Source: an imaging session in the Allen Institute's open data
# Visual cortex keeps firing between the pictures, in a mouse that answers late or not at all

A picture flashes for a quarter of a second, and the screen is then grey for half a second. One might expect primary visual cortex to fire at the picture and rest in the gap. In this patch of its upper layers, the excitatory population was only about 6% less active late in the gap than during a repeated picture. The activity had moved to other cells. One set fired while the picture was on, a second when it vanished, and a third in the remaining grey. All three were choosy about which picture it had been.

The mouse was unusual too. After 24 earlier sessions with these pictures, it earned a reward on only 12 of 283 picture changes. Yet its running shows that it noticed many of them, and the pictures it ignored were represented perfectly well in the cells under the microscope.

## The circuit and the experiment

Excitatory cells in layer 2/3 of primary visual cortex combine input from layer 4 and the thalamus with local inhibition, feedback and signals about movement. They pass the result to higher visual areas. Here 666 of them were imaged in one plane, 175 µm deep, at 31 frames per second, in a 134-day-old male mouse in the Allen Institute's Visual Behavior project.

The task was standard. One of eight natural pictures flashed every 0.75 s and changed to another after a median of about 10 s. A lick 0.15–0.75 s after a change earned water, and licking too early postponed the change. About 4% of flashes were omitted. Five minutes of grey came before and after the hour-long task, and a 30-second film then played ten times. The mouse ran for 90% of the task, and its mean speed was 26 cm/s.

The cells carried GCaMP6s, a calcium indicator whose fluorescence takes over a second to fade. A cell that is bright during the gap may therefore have fired earlier, but a cell that is getting brighter must be taking in new calcium. Below, "activity" means firing inferred from fluorescence, and ΔF/F is the fractional change in brightness. The glow of the surrounding axons and dendrites, called neuropil, has been subtracted. It began to rise about 40 ms after a new picture appeared, so the stimulus and imaging clocks agree.

## 1. Nearly half of the flash-locked cells fire after the picture has gone

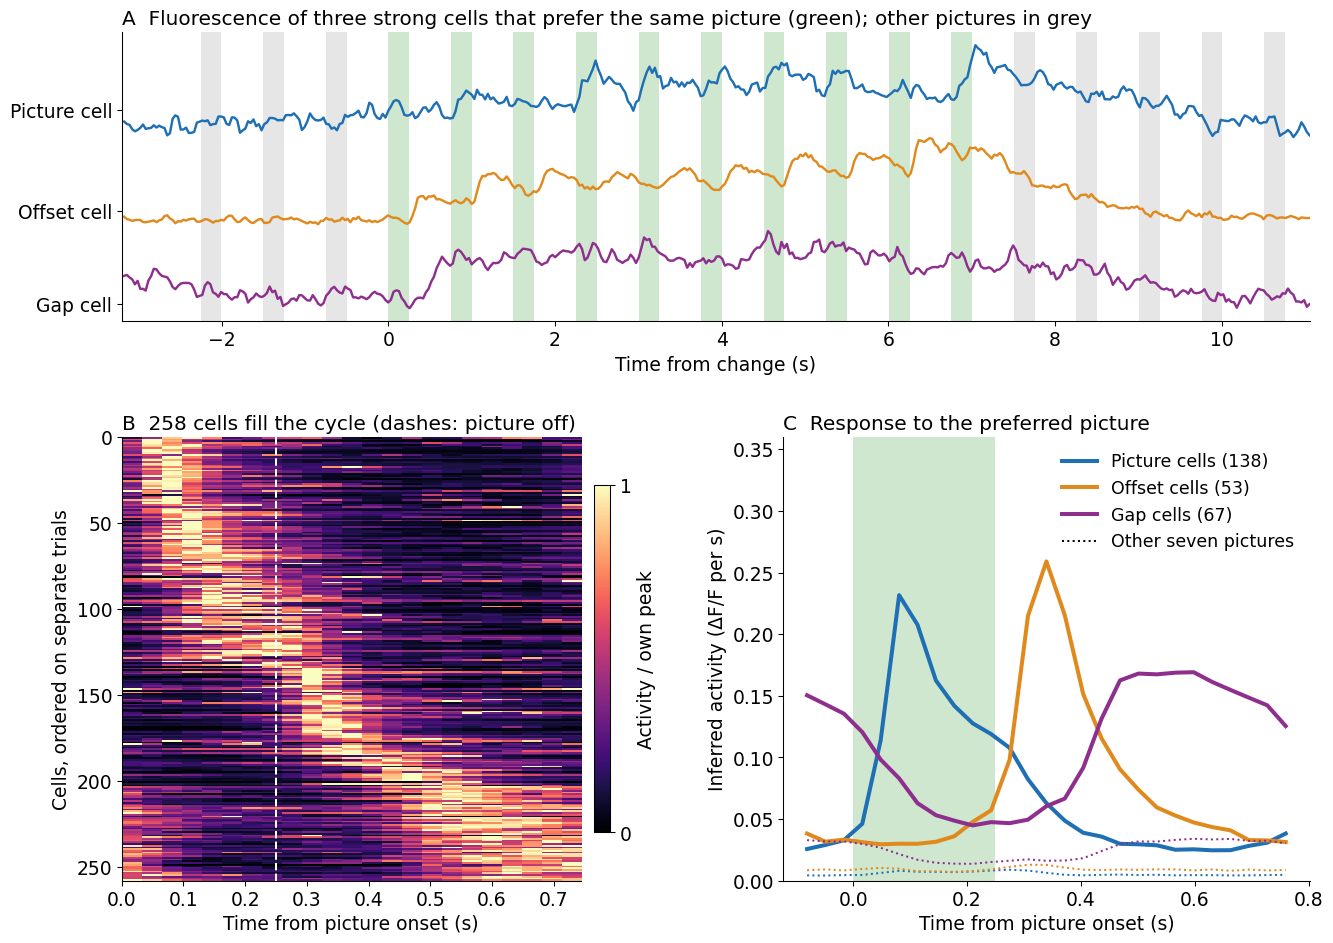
In all, 258 cells (39%) brightened reliably, by at least 1%, at a fixed point in the cycle of at least one picture. With flash times scrambled, about one cell did. They can be sorted into three groups:

- **Picture cells** (138) fired while the picture was on, with a median peak 0.11 s after onset.
- **Offset cells** (53) peaked at 0.34 s, about 90 ms after it disappeared.
- **Gap cells** (67) started at about 0.4 s, peaked at 0.60 s, and were still firing when the next picture arrived.

The groups are divisions of a fairly continuous sequence (panel B), but nearly every cell kept its place. Of cells sorted in the first half hour, 93–98% favoured the same part of the cycle in the second. None of the 67 gap cells brightened reliably while its preferred picture was actually on the screen.

Gap cells are not a product of neuropil subtraction: 65 of the 67 also brightened in the gap without it, when the neuropil around them was typically dimming. The proportions do depend on it. If most of the neuropil is left in, its own flash response makes over 400 cells look like picture cells, and the later groups shrink to about a fifth of the total. Movement of the brain locked to the flashes averaged less than a pixel.

Picture and offset cells probably reflect the same kind of computation. A receptive field that prefers a local brightening is driven either when a bright patch appears or when a dark patch returns to grey. Both groups peak about a tenth of a second after their screen transition, as that account predicts. Gap cells are too slow for it.

## 2. Gap cells signal which picture has just been shown

The median gap cell was six times as active after its preferred picture as after the other seven, measured on trials not used to choose the preference. The ratio was seven for offset cells and twelve for picture cells. Every picture had its own gap cells, between 4 and 14 of them.

Fresh rises in fluorescence alone, a strict measure that discards lingering glow, identified the picture on 72% of single flashes while it was on. They did so on 56% just after offset and on 43% late in the gap, against a chance level of 12.5%. The 67 gap cells alone gave 41%. A readout trained during the picture scored only 15% in the gap, so the late pattern is not a copy of the early one.

Gap cells also have a character of their own. On the long grey screens they were five to seven times as active as picture cells, and any flash tended to quieten them. One could suppose that they merely return to their resting rate between flashes. That roughly describes them after non-preferred pictures. After the preferred picture, however, they reached five to six times their rate on the later grey screen.

Late, stimulus-selective firing is known from other work. Gratings flashed for 17–50 ms evoke a second depolarisation in mouse layer 2/3 that begins after about 0.4 s and lasts up to 2 s (Funayama and colleagues, PLoS Biology, 2015). The onset here is similar, but that study saw no clear late wave after flashes longer than 0.2 s, so the mechanism may differ. My guess is that each picture leaves a spatial pattern of adaptation, in the retina or later, so that plain grey briefly acts as a negative afterimage. Rebound from picture-specific inhibition would look much the same, and this recording cannot separate the two.

## 3. When a flash is omitted, the trace fades and a ramp grows

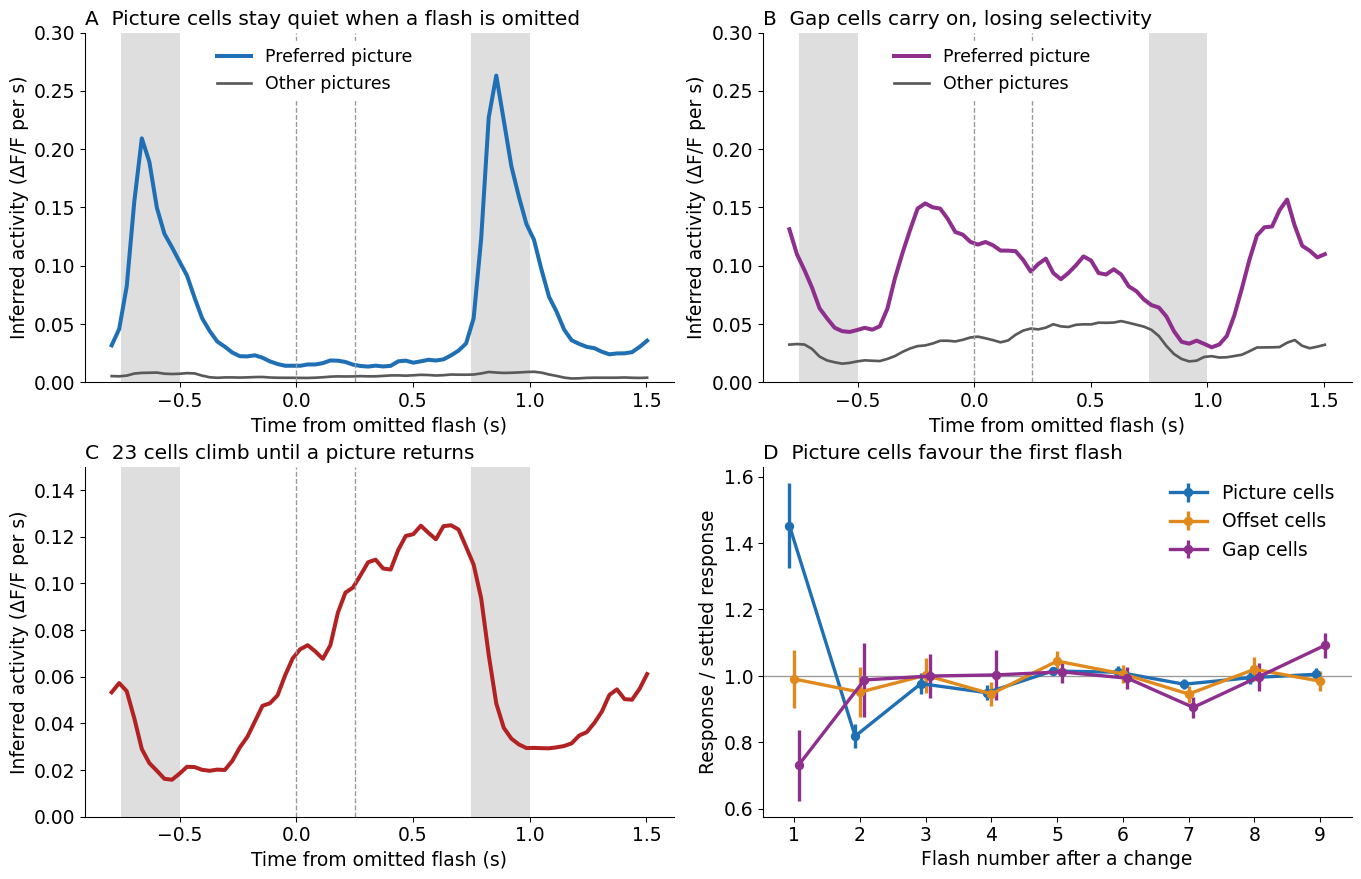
An omission stretches the gap from 0.5 to 1.25 s. Picture and offset cells did not stand in for the missing flash. In the last half second of the long gap they were at 11–12% of their usual response, and leftover fluorescence could explain even that. Gap cells as a group were still at 59%, and the median gap cell at 41%. Their fluorescence held level across the omitted cycle, while that of the other two groups fell by about 40%.

It takes a real picture to switch gap cells off sharply. In the time slot of the next flash they kept 68% of their activity if the flash was omitted, but 34% if it came. The figure was 34% whether the picture was the same or new. They therefore showed no sign of comparing the new picture with the old.

They also make a poor memory. Their group preference for one picture shrank from about fourfold in a normal gap to 1.7-fold at the end of a long one, partly because their activity after other pictures grew by half (panel B). By then the strict readout of all cells had fallen from 43% to 18%. That readout misses steady firing, so it understates what remains, but both measures point to a trace that decays over about a second.

Meanwhile 3–5% of cells, depending on the criterion, brightened through omissions. Panel C shows 23 of them, including 13 gap cells. Their climb began in the ordinary gap, continued past the expected flash time, and collapsed when a picture returned. This looks more like gradual release from suppression than a timed signal of surprise. Electrical recordings in the same task also found ramps that run uninterrupted through omissions (Nitzan and Buzsáki, Science Advances, 2025). With familiar pictures, VIP interneurons ramp in this way, whereas such ramps are rare in excitatory cells (Garrett and colleagues, eLife, 2020). VIP cells inhibit other interneurons and so could release these few cells, but they were not recorded here.

## 4. A change boosts picture cells and recruits otherwise quiet ones

On the first flash after a change, picture cells responded 1.45 times as strongly as they did once the picture had repeated several times (panel D; 95% interval 1.2–1.7). The excess was gone by the second flash. An omission restored part of it, making the next response about 26% larger.

The three groups miss the cells that tire fastest. A few dozen otherwise quiet cells answered the first flash of a particular picture, about 3.5 times as strongly as its later repeats. Their responses were small, however, and picture cells supplied the largest share of the extra activity.

Offset cells showed no excess, at 0.99. Gap cells were, if anything, weaker after the first flash, at 0.73. That shortfall was absent from simple rises in fluorescence, so the firm result is that they lack the clear first-flash excess of picture cells.

The dip in picture cells on the second flash appears to come from behaviour. The mouse often slowed after a change, and when it kept running the dip largely disappeared while the first-flash excess remained.

A response that shrinks after one use and partly recovers in a pause suggests depressing synapses. Modelling of this task has favoured such adaptation over persistent firing as the memory that reveals a change (Hu and colleagues, PLoS Computational Biology, 2021). This session fits that view and adds a qualification: picture-specific firing does bridge the normal gap, whether or not the animal uses it.

## 5. A hundred cells identify the picture, and they also report running

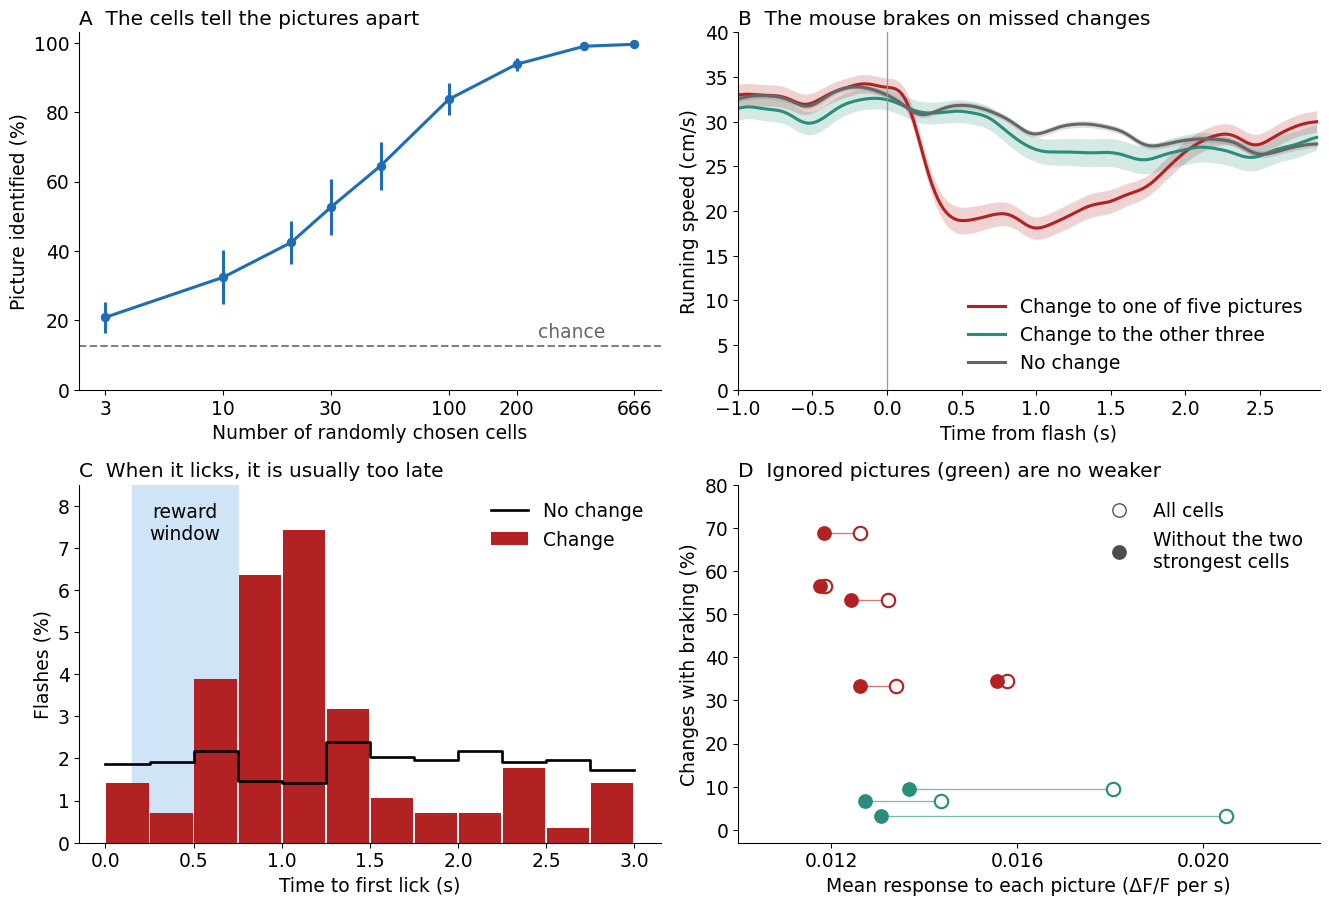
Because most responsive cells favour one or two pictures, a small sample knows little. On single flashes kept aside for testing, activity in 10 random cells identified the picture 32% of the time. Thirty cells gave 53%, 100 gave 84% and 200 gave 94% (panel A). The whole population exceeded 99%, and reached 98% on the first flash of a new picture, when no earlier repeat could help. Running, pupil, gaze and brain motion together gave only 16%.

The fact of a change was harder to read than the picture's identity. All 666 cells caught 62% of changes at a threshold that mistook 5% of repeats for changes.

Running altered the strength of the signal. When the mouse stood still, the summed response of each group was roughly a third to a half smaller than when it ran. In gap cells this effect lay mostly in the strongest responders, and the group kept the same picture preference, about fourfold, in both states. Running speed could itself be estimated from the population, with a correlation of 0.56 from 100 cells and 0.80 from all of them. This is consistent with the well-known increase in visual gain during locomotion.

## 6. The mouse brakes for some pictures and ignores others that drive this patch just as well

Judged by rewards, the mouse was at chance. Its first lick fell in the reward window after 4.6% of changes and 4.8% of comparable repeats. In the following 0.75 s, however, it began licking after 17% of changes and only 5% of repeats (panel C). When it answered at all, it did so at about one second, after the reward had lapsed.

Its legs were quicker. Slowing began about 0.2 s after a change. Of 245 missed changes that found it running, it cut its speed by more than half on 33%, compared with 12% of repeats. A lick followed 56% of these brakings and only 3% of the other missed changes. A plausible reading is that the mouse habitually slowed down before licking, and that this took too long.

Braking depended strongly on which picture arrived, ranging from 3% to 69% across the eight. Five pictures together produced it on 74 of 151 changes. The other three produced it on 6 of 94 (panel B). This grouping was made after seeing the data, but the same pattern appeared in both halves of the session.

The three ignored pictures were not weak stimuli here. They evoked about a third more total activity than the other five, although two exceptionally strong cells supplied almost all of that difference. Without those two, the sets were within 2% of each other (panel D), and the neuropil brightened equally for both. Changes to either set were also about equally readable from the cells, with roughly two thirds caught. This mouse's choices were therefore not a simple threshold on total activity in this patch. The bias may arise in other parts of the visual map or in the circuits that read it.

There is some evidence for a link on single trials. Picture cells responded at 2.1 times their settled level on changes with braking, and 1.4 times on those without. The relation was weak once picture and prior behaviour were allowed for (correlation 0.19). Activity in the first 160 ms, before the legs slowed, also predicted braking (0.31), but a stricter measure of that early activity did no better than chance. Whether these cells help to trigger the stop remains open.

## 7. A film recruits many cells that the task leaves quiet

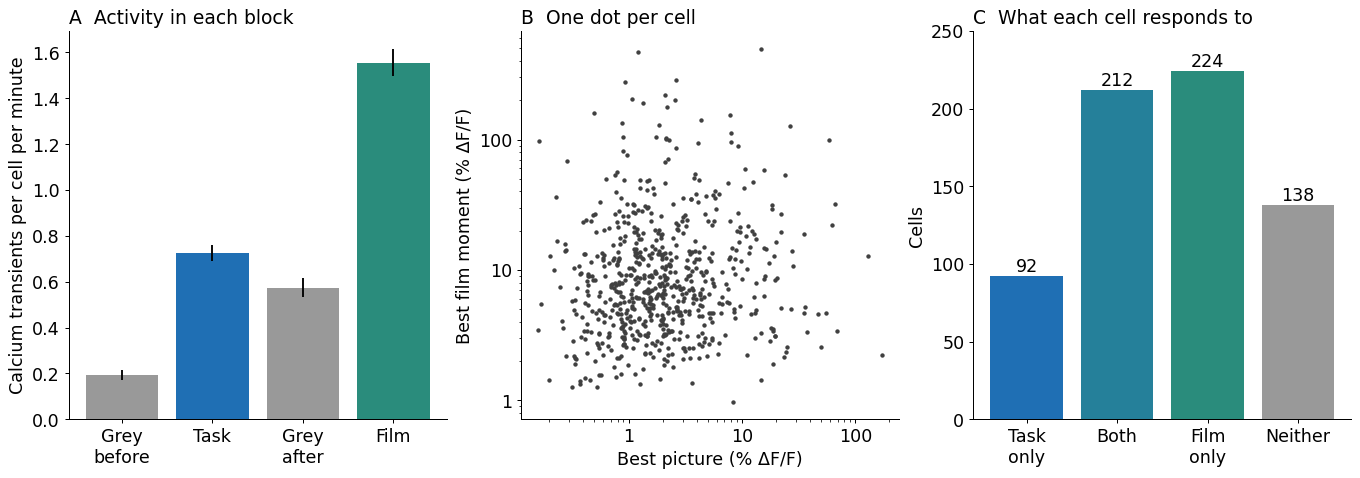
Large calcium transients were rare. The average cell produced 0.72 per minute during the task and 1.55 during the film. Drift and arousal are unlikely to explain the doubling. In the last five minutes of the task the rate was still 0.68, with a similar pupil size and faster running than in the film.

Counting responses to changes and omissions, and sustained picture preferences, 304 cells responded to something in the task. The film repeatably drove 436 cells by at least 5% ΔF/F, including 224 with no task response. A cell's best picture response said almost nothing about its best film response (rank correlation 0.11). Of the 39 cells that the film drove by more than 50%, a third or more had no task response. Most likely, eight still pictures simply miss the features, including motion, that many cells need. Long familiarity may contribute, since familiar pictures are known to evoke less activity than new ones (Garrett and colleagues, 2020).

That leaves 138 cells, about a fifth, with no clear response to anything shown, or about a third if the film threshold is doubled. They were alive, typically producing 10–20 transients each in 75 minutes. Cells that never fired would probably not have been detected at all.

The boundaries between blocks also mattered. When the film replaced five minutes of grey, the neuropil brightened by 36%, about eleven times its response to a picture change. Within a second 64 cells had fired strongly, against about 10 at later restarts of the loop. When the task ended, picture cells lost more than half of their transients, whereas gap cells barely slowed, from 1.24 to 1.08 per minute. The grey screen after the task held roughly two to three times as many transients as the one before it. The pupil was by then 15% wider and running half as fast, so this cannot be credited to the pictures.

## What this session suggests

These findings come from one plane in one mouse on one day, and a slow indicator blurs their timing. Within those limits, the grey between flashes is an active state for layer 2/3. Picture cells report what is present and emphasise what is new. Offset cells report what has just gone. Gap cells, which tend to be active on a blank screen anyway, carry a fading trace of the last picture until the next one quietens them. The circuit did all this for an hour while the animal earned almost nothing, so the poor score did not come from a failure of these cells to tell the pictures apart.

